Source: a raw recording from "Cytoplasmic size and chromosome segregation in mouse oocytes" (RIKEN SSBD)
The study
The authors make the cytoplasm of mouse oocytes smaller (halved) or larger (doubled), film controls alongside, and compare the spindle, which has no centrosomes, and the chromosomes during meiosis I.

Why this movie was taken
It is one of many raw recordings collected to compare oocytes of different cytoplasmic size. Whether this oocyte is halved, doubled or control was not recorded, nor was its stage at the first frame. Left panel: confocal fluorescence, a maximum projection of 11 planes 4 µm apart, so depth is lost. Green (EGFP) is probably spindle microtubules and magenta (mCherry) probably chromosomes; both are inferred, as the archive names no markers. Right panel: transmitted light, middle plane only. 200 frames about 5.04 min apart, 0 to 1003 min; 15 frames are missing and black. 0.119 µm per pixel, 53 µm field, so parts of the cell may lie outside it. Jumps of the whole field are probably the microscope re-centring on the chromosomes. Images are smoothed, gamma 0.8, with fixed contrast per channel, so a weak channel may show mostly background; bleaching is uncorrected. The recording was not chosen for its content and may be uneventful.

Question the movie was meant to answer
How do the spindle and chromosomes behave over time during meiosis I in an oocyte, for comparison between oocytes of different cytoplasmic size?

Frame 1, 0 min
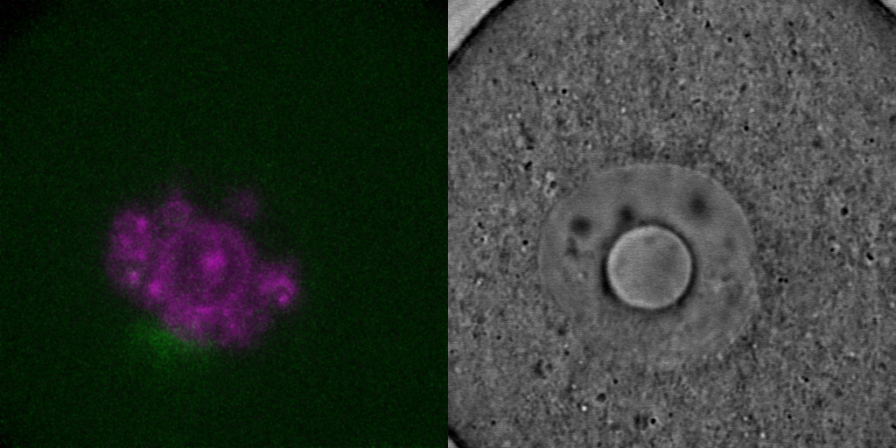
This is a fully grown mouse oocyte still in prophase I arrest or only just leaving it: its nucleus, the germinal vesicle, is intact, about 25 µm across, with a smooth outline that excludes the granular cytoplasm. Inside sits a nucleolus about 10 µm wide. Chromatin (the probable mCherry label) rims it and forms clumps and small rings, probably around the smaller dark nuclear bodies; no separate bivalents are resolved. The rim suggests the "surrounded nucleolus" state, which in other work marks oocytes competent to mature.

The probable microtubule label is faint throughout the cytoplasm, with one diffuse patch against the nuclear edge. This is probably a microtubule-organizing centre, since mouse oocytes lack centrioles and use such centres instead. There is no spindle yet.

Normally, Cdk1 activation breaks down the envelope, microtubules grow around the chromosomes, and motors sort them into a bipolar spindle. Bivalents align over hours, then anaphase sends half into a polar body. The experiment asks how cytoplasmic volume affects this, since it could set the supply of spindle components and dilute nuclear factors and the checkpoint signal. Extrapolating the visible cell edge gives a diameter near 70–75 µm, close to an unmanipulated oocyte, but that cannot assign the group.

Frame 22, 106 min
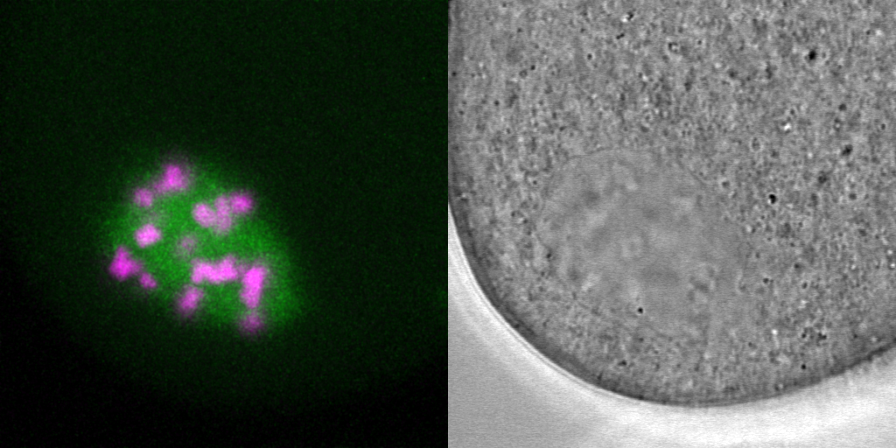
The oocyte has left prophase arrest and is building its meiosis I spindle. Germinal vesicle breakdown fell between 45 and 50 min: at 45 min the nuclear outline and nucleolus could still be seen, and by 50 min the nucleolus was gone and the clear area had shrunk and blurred. Cdk1 activation probably drove this. Chromatin was already condensing into threads at 45 min, before the nucleus collapsed, and by 50 min a dense cluster lay probably where the nucleolus had been.

By 66–71 min the threads had shortened into compact bodies, gathered within about 17 µm, and microtubules were appearing among them. Ran-GTP around chromatin and acentriolar organizing centres probably promote this growth. The organizing-centre candidate seen at 0 min was no longer distinct by 35 min, so its contribution is unclear.

By 91 min separate bodies, probably bivalents, had spread to about 20 µm, and the microtubule mass kept growing and brightening to 106 min. Microtubule forces probably push them outward. The mass lies off-centre, its chromosomes about 18 µm from the nearest cortex of a cell near 36 µm in radius. It has no clear poles and the bivalents no plate. Granules remain excluded from this zone; its faint rim is probably surrounding membrane.

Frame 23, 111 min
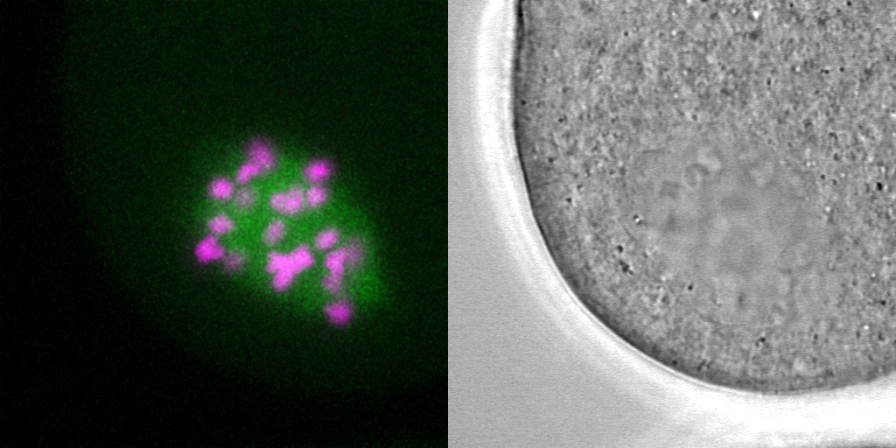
The oocyte is still in the early, poleless phase of spindle assembly, with its bivalents jostling locally while their overall arrangement holds. Allowing for the shift of the whole cell in the field, most chromatin bodies keep their neighbours but move about 1 to 3 µm in five minutes. One near the lower edge closes on the cluster beside it, and another now stands apart above that cluster. Microtubule-based forces, from chromokinesins or passing kinetochore contacts, probably drive this. Because depth is lost, some apparent joining or separating could be rotation or overlap.

The chromosome group still spans about 20 to 21 µm, at most 1 to 2 µm longer than before, so outward spreading is slight at best. More bodies are now individually resolved, but they form neither ring nor plate. The microtubule mass remains diffuse among them, with no clear gain in brightness, consistent with sorting into a bipolar array having yet to begin.

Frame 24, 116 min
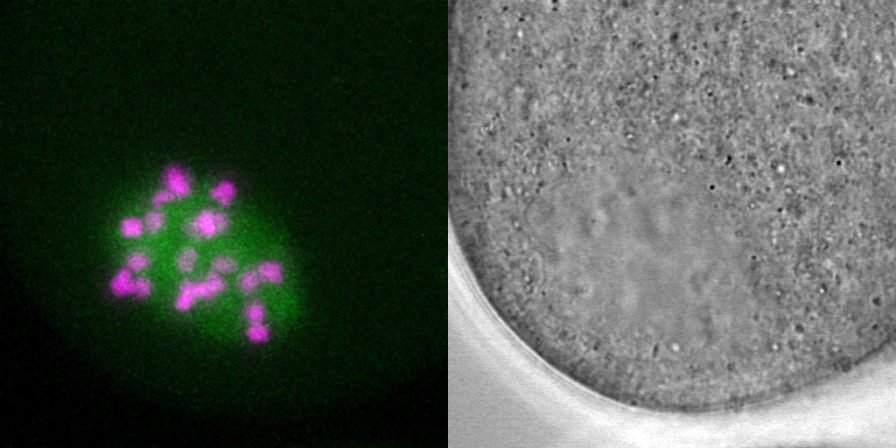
The bivalents keep rearranging locally inside a microtubule mass that still has no axis. The whole oocyte shifts in the field, cell edge included, so this is not spindle migration. After allowing for that shift, most chromatin bodies move about 1 µm or less and keep their neighbours. A few go further: one body moves about 2 µm inward toward the central cluster, and another joins the pair above the centre. Near the lower end, one body leaves its upper neighbour (gap about 2.4 to 3.7 µm) and comes to touch the lowest one.

Such mixed directions suit transient, unbalanced microtubule pushes and pulls on individual bivalents rather than a coordinated force along one axis, though projection could create some contacts.

The group's span is unchanged at about 21 µm between the outermost centres, so the slight spreading suspected at 111 min has not continued. Microtubule signal is about as bright as before and still extends beyond the chromosomes on one flank, which does not yet mark a pole.

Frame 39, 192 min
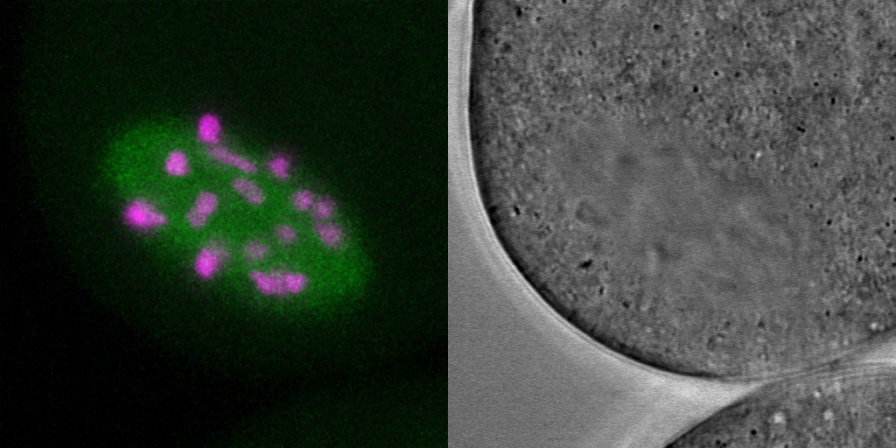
The oocyte has turned its poleless microtubule mass into an elongated, probably bipolar spindle, roughly 2.4 hours after envelope breakdown. The mass lengthens from about 26 to 35 µm between 116 and 166 min, with little further change, keeping one long axis and a nearly constant width of about 18 µm. The granule-free zone elongates with it. Plus-end motors such as kinesin-5 probably slide antiparallel microtubules apart; the broad ends suit acentriolar poles, although no discrete organizing centres are resolved. The spindle lies side-on, nearly parallel to the nearest cortex.

The bivalents first spread with this growth: the span of their centres along the axis rises from about 19 to 26 µm by 166 min, with a few near one end. It then falls to about 20 µm by 192 min, leaving both spindle ends nearly chromosome-free. This suggests early congression, probably by chromokinesins and kinetochore motors, though there is no plate yet. Many bodies lie along the spindle's edges, resembling the surface arrangement known in mouse oocytes. One narrow, 5 µm body lies nearly parallel to the axis, perhaps a bivalent under tension, or two overlapping.

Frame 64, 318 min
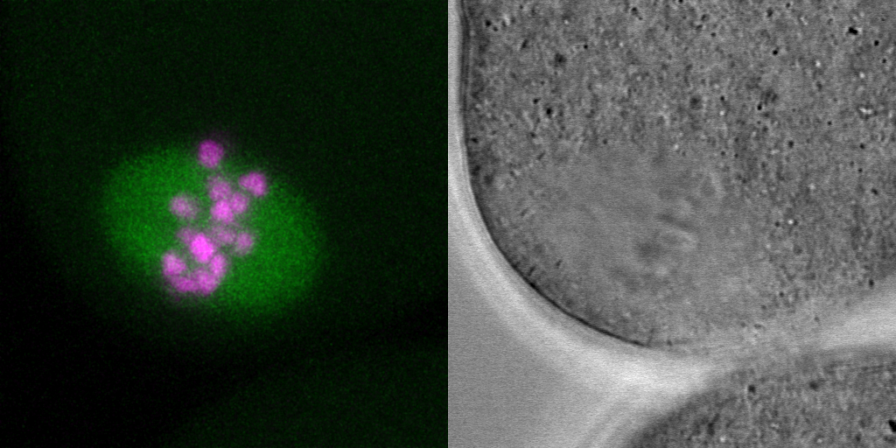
The bivalents have congressed to the spindle's middle, giving a loose prometaphase plate about 4.5 hours after envelope breakdown. They do not gather steadily: their span along the spindle axis is about 24 µm at 207–212 min, falls to 16 µm by 232 min, and opens again to 21–23 µm at 237–242 min, when a few lie toward both spindle ends. It is back to 16–17 µm by 252 min, about 10 µm from 267 min and 8 µm by 318 min. Chromokinesins and kinetochore motors probably drive this as attachments become more balanced, with early attachments perhaps lost and remade; none are visible here.

The bivalents now form an uneven band across the spindle, with both halves nearly clear of chromosomes. One compact body, probably the same bivalent, stays at or just outside the microtubule margin from 232 min, yet level with the plate region.

The spindle shortens as they congress, from about 35 to 30 µm by 227 min, partly recovering to 33 µm at 252 min, then to about 27 µm by 307–318 min, perhaps as balanced kinetochore attachments resist outward sliding; tilt could also foreshorten it. No homologues have separated. The spindle stays within about 20° of parallel to the nearest cortex, and its flank comes from about 9 to 6.5 µm of the cell edge, mostly late; oocyte rotation could mimic this.

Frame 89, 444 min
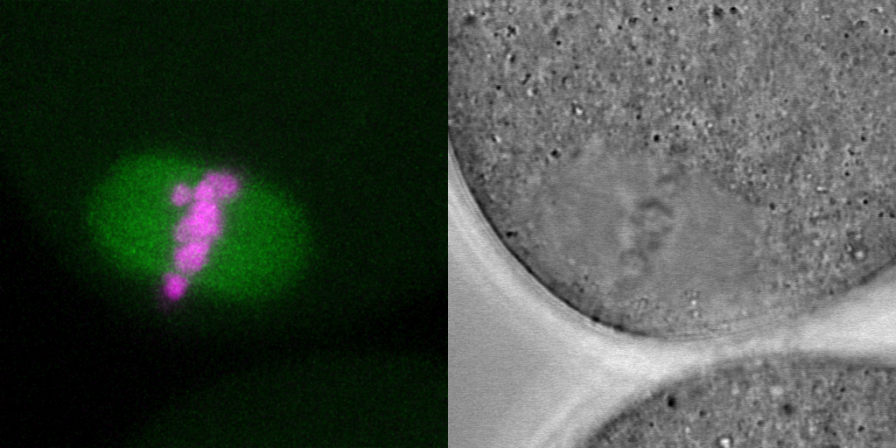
The oocyte tightens its loose plate into a near-metaphase one but repeatedly loses single bivalents from it. By 338 min the bivalent centres span only about 5 µm along the spindle axis, down from about 8 µm, but this lasts only minutes. At 363 min one bivalent lies about 5 µm off the plate toward one pole. Another sits about 6 µm off at the spindle edge, on the same side, from 373 to 393 min. The band has partly regathered by 403 min, but at 418 min a bivalent lies 5 to 6 µm off toward the opposite pole. From 428 to 444 min most form a compact plate about 5 µm thick, with one about 3 to 4 µm off. Whether any stray is the same bivalent is unclear.

Such losses and returns, on both sides, probably reflect unstable kinetochore attachments being released and remade, as Aurora kinases promote in other oocyte work. Some bivalents still sit at the spindle margins.

The spindle measures about 27 µm at both ends of the interval; its shorter appearance at 378–403 min could be tilt. No homologues have separated about 6.6 hours after envelope breakdown. The spindle edges sideways toward the cortex, still nearly parallel to it: its flank goes from about 6.5 to 4 µm from the cell edge, which suggests slow migration, though rotation of the oocyte could contribute. The checkpoint may still be active, but this is not visible.

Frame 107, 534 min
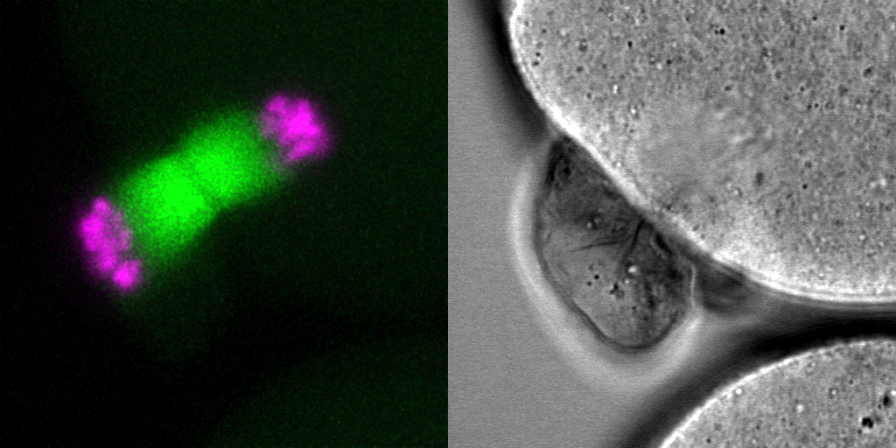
The oocyte has gone through anaphase I and is extruding its first polar body, turning its spindle from parallel to perpendicular to the cortex as it does so. Alignment kept failing late: at 494 min at least two bivalents lay about 5 µm off on opposite sides. By 509 min all sat in the tightest plate so far, and by 514 min homologues had separated into two sets about 11.5 µm apart. Anaphase therefore began about 7.7 hours after envelope breakdown, within about five minutes of that plate. APC/C activation and separase cleavage of arm cohesin probably triggered it.

One chromosome trailed the oocyte-side set by about 5 µm at 519 min and closed with it by 524–529 min. Separation slowed, from about 21 µm at 519 min to 26 µm at 534 min, probably through midzone sliding.

The spindle lay about 11 µm deep and within 10° of parallel to the cortex until 514 min, then reached about 45° by 524 min and 80° by 534 min. The cortex was smooth at 514 min; by 519 min it had a large bulge, with a second, paler one beside it. In meiosis II two bulges form over a parallel spindle, and rotation fills one (PMC6168559); something similar probably happens here. The central spindle has narrowed from about 15 to 8 µm, brightened and become notched near the protrusion's base. An actomyosin furrow is probably compacting its microtubules; abscission is not shown.

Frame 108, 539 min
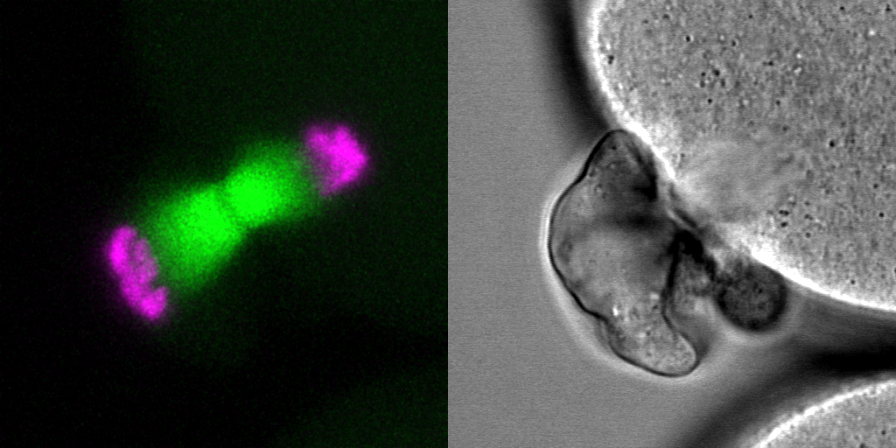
The oocyte is closing the cytokinetic furrow around its central spindle while the chromosomes scarcely move. The microtubule waist tightens from about 8 to 6 µm in five minutes, level with the base of the protrusion, and the microtubules on either side look denser, especially on the oocyte side. Actomyosin contraction is probably compacting them. A thin dim line crosses the waist; it probably marks the antiparallel overlap, where in other dividing cells dense midzone proteins exclude tubulin labels. The two halves remain joined, so this is ingression, not abscission.

The chromosome sets go from about 26 to 28 µm apart, a small gain, so poleward separation is nearly finished. Each set stays compact, with no lagging chromosome visible.

The polar body changes from a smooth dome to a lobed shape, as uneven cortical contraction could produce. The small body already lying in the angle between it and the oocyte at 534 min is now round and about 8 µm across. It lies where the second, smaller bulge formed at anaphase, so it is probably that bulge, left without a spindle pole and pinched at its neck; one plane cannot show whether it is still connected to the polar body or the oocyte.

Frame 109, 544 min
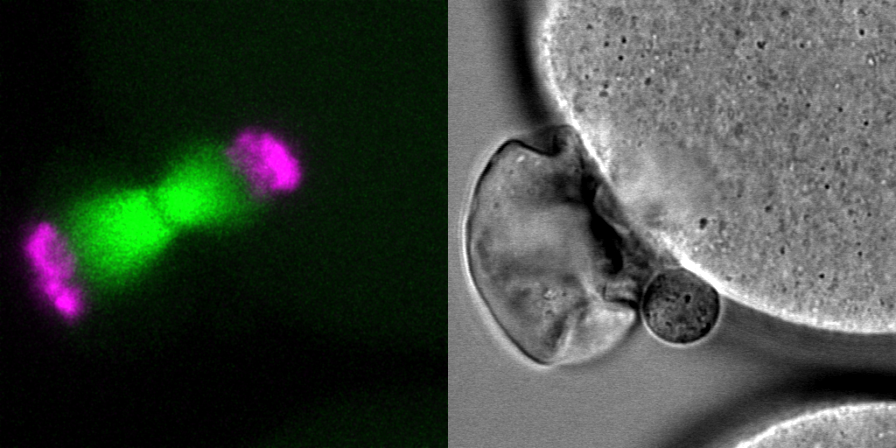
The oocyte continues to close its furrow around the midzone, at a slower pace. The microtubule waist narrows from about 6.5 to 5.5 µm, and the dim line across it sharpens, supporting the idea of dense antiparallel overlap there. Microtubules stay densest on either side of that line and thin toward the chromosomes, as expected of a spindle being bundled into a midbody. The two halves still meet, so abscission is not shown.

The chromosome sets move from about 27.5 to 28.5 µm apart, again near measurement error but consistent with slow residual midzone sliding. Individual chromosomes in the polar-body set are harder to distinguish, which could be clustering or overlap.

The polar body draws in its trailing lobe and becomes broader, with a new indentation at the opposite end, so its cortex is probably still contracting unevenly. The adjoining round body, about 9 µm across and granular, now has a sharp, complete outline in this plane. It may be a pinched-off cytoplasmic fragment, though improved focus or an out-of-plane connection remains possible.

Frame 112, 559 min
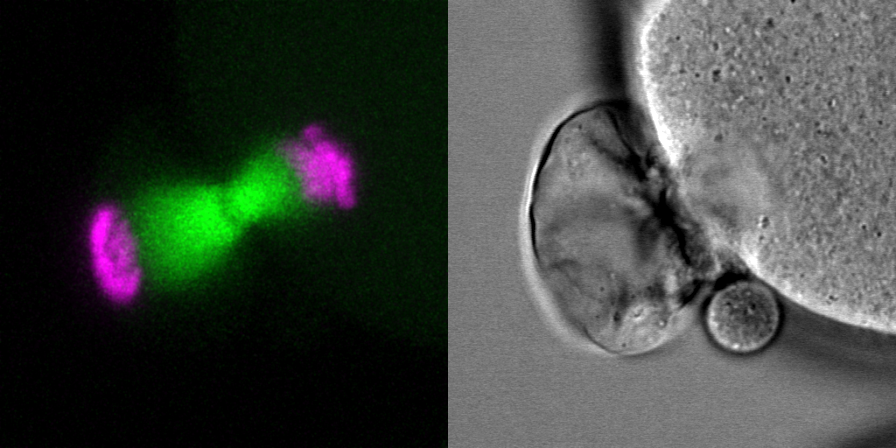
The oocyte keeps thinning its central spindle while its chromosome sets show no further gain in distance. They stay about 27–29 µm apart, and slightly nearer at the end. Because the polar-body set now resembles a tilted ring, turning of the axis out of the imaging plane could hide continued slow sliding. The microtubule waist narrows only slightly, to about 5 µm, and its dim line persists. Microtubule signal falls over the last ten minutes, and the oocyte half becomes narrower than the broad, diffuse polar-body half. This probably reflects microtubule loss outside the stabilised midzone bundle, though a focus shift could contribute. The halves still meet, so abscission is not shown.

The oocyte set looks looser, with single chromosomes projecting; rotation could explain this too.

The polar body deepens its end indentation by 554 min, then rounds out by 559 min, so its cortex is still unevenly contractile. Dark folds now converge near the waist, as membrane puckered by a furrow would. The adjoining round body keeps its complete outline, favouring a separate fragment.

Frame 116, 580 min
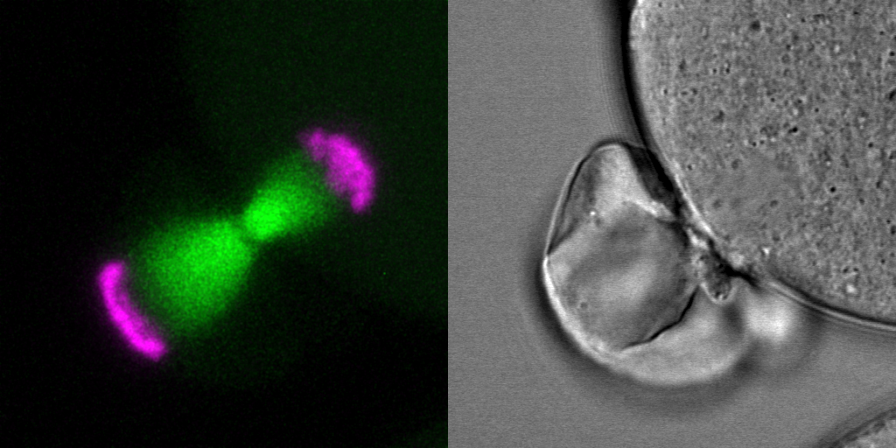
The oocyte keeps tightening its midzone into what is probably becoming a midbody: the microtubule waist narrows to about 4 µm and still carries its dim line. On the oocyte side microtubules remain dense beside the waist. On the polar-body side they form a broad cone that fades several micrometres short of the chromosomes, as if microtubules nearest the former pole are being lost. The halves still meet, so abscission is not shown.

The chromosome sets go from about 27 to 31 µm apart, but the polar-body set also changes from a tilted ring to a thin curved plate seen edge-on. The axis therefore probably rotated into the imaging plane. Since 31 µm exceeds any earlier distance by about 2.5 µm, either slow midzone sliding has continued or earlier distances were foreshortened; this movie cannot separate the two.

The polar body becomes angular by 570 min, then shows a sharply folded inner boundary inside a rounder outline, consistent with turning plus cortical contraction. The adjoining round body drops out of focus, so its separation remains unsettled.

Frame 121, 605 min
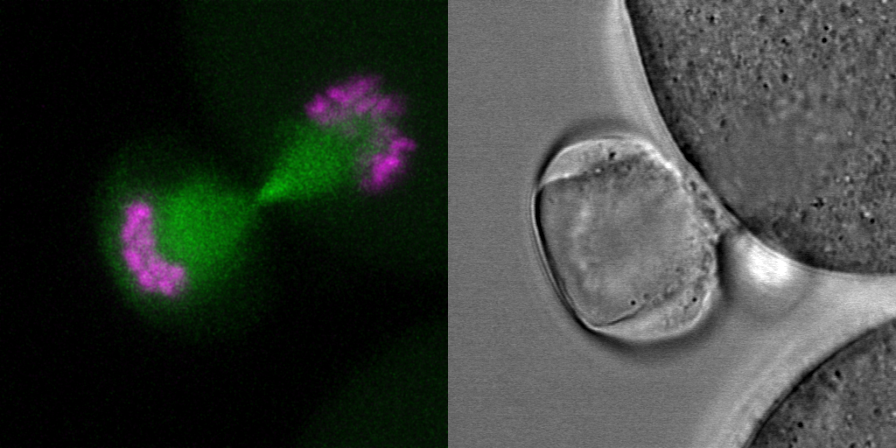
The oocyte pinches its midzone down to a narrow stalk while dismantling much of the anaphase spindle. The microtubule waist holds near 4 µm with its dim line until about 590 min, then tapers to a point under 2 µm wide at 605 min, the dim line no longer distinct. This is probably a maturing midbody; with the halves still meeting at a tip, abscission is not shown.

Microtubule signal falls steadily on both sides. In the polar body it becomes a rounded haze extending beyond the chromosomes, as if microtubules are depolymerising and freeing tubulin. In the oocyte a weaker cone remains. Chromatin dims too, so focus may contribute, but it would not explain the haze.

The chromosome sets reach their greatest distance, about 32 µm, at 585–595 min, then return to about 30 µm. From 595 min the oocyte's chromosomes spread from a compact plate into an arc of separate bodies with no nucleus visible, suiting direct passage toward meiosis II; this spreading, rather than movement of the whole set, may account for the shorter distance, though rotation could contribute to both. The polar body smooths its folds and rounds up, probably as cortical contraction relaxes.

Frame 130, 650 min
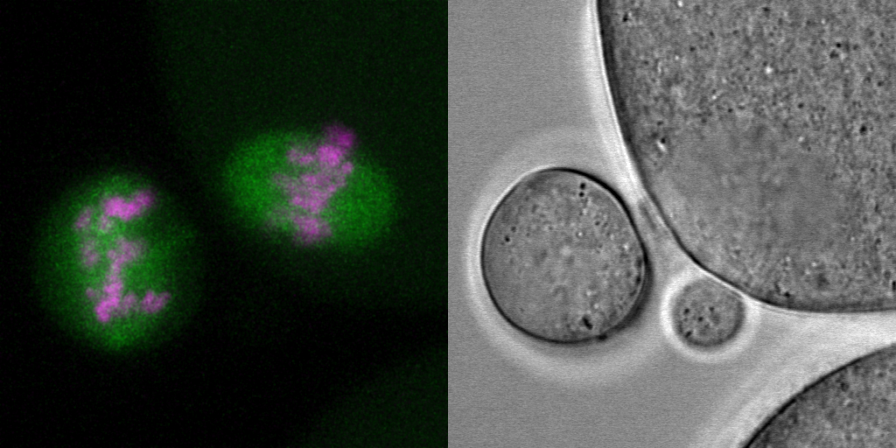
The oocyte passes straight from meiosis I into meiosis II, rebuilding a spindle without forming a nucleus. By 615 min the old cone's microtubules surround the scattered chromosomes, now presumably dyads. By 625–635 min they form a barrel about 21 by 13 µm. This is far faster than in meiosis I, as in other mouse oocytes, where the second spindle becomes bipolar within minutes in a cytoplasm enriched in the crosslinker Prc1 (PMC7253481). Persisting Cdk1 activity or its early rise probably keeps chromatin condensed while Ran and motors rebuild the array.

One chromosome lies at the pole farthest from the polar body until 625 min, but is no longer separate at 635 min. Most now form a rough band midway along the spindle, suggesting rapid congression. The spindle swings about 45° relative to the nearby cortex, from about 75° at 610–615 min to 30° at 645–650 min, so it is turning within the cell rather than with it, though depth is lost.

The microtubule stalk fades by 625 min; this does not prove abscission. The polar body becomes a smooth sphere about 20 µm across, its chromosomes scattered through tubulin signal without clear poles. The small round body now stands clear of it, strengthening the separate-fragment reading.

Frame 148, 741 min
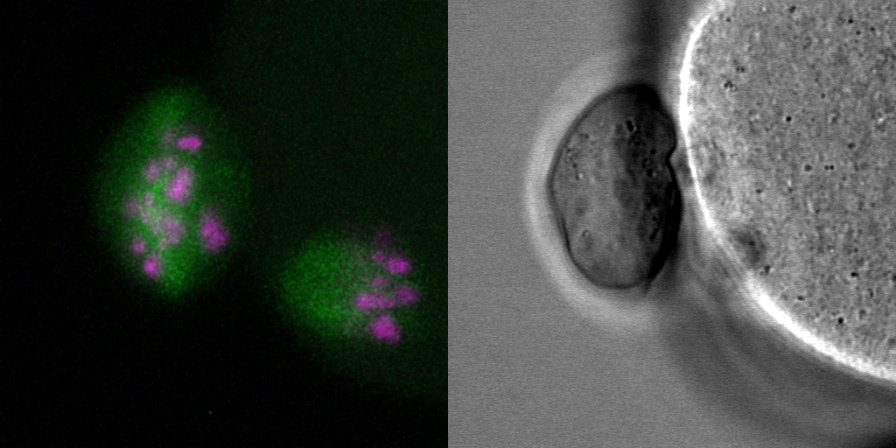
The oocyte finishes laying its meiosis II spindle parallel to the cortex and keeps it metaphase-like, with no anaphase visible. The axis goes from about 30° to the cortex at 650 min to within 10° by 655–660 min, and stays within about 15° while it can be measured. This is the position metaphase II spindles actively hold in other mouse oocytes (PMC8448345). The chromosomes fluctuate between band and cluster: broad at 665 and 675–680 min, tightest (about 5 µm thick) at 690–696 min, broad again at 726 min. Unstable kinetochore attachments could cause this, but so could spindle tilt. By 741 min only a few chromosomes and one spindle half are visible, most likely because the rest has left the imaged depth, as the focus also shifts; it is not evidence of a monopolar spindle. Metaphase II arrest is expected but not yet proven.

The polar body changes from a round profile to a flattened one of about 24 by 15 µm against the oocyte, through adhesion or crowding, or because it has turned edge-on. It also sits farther from the spindle around the oocyte surface, fitting a loosened connection, though rotation could contribute. Its chromatin resolves into scattered compact bodies within diffuse tubulin, still without a nucleus or clear spindle. The small fragment leaves focus beside the oocyte after 680 min.

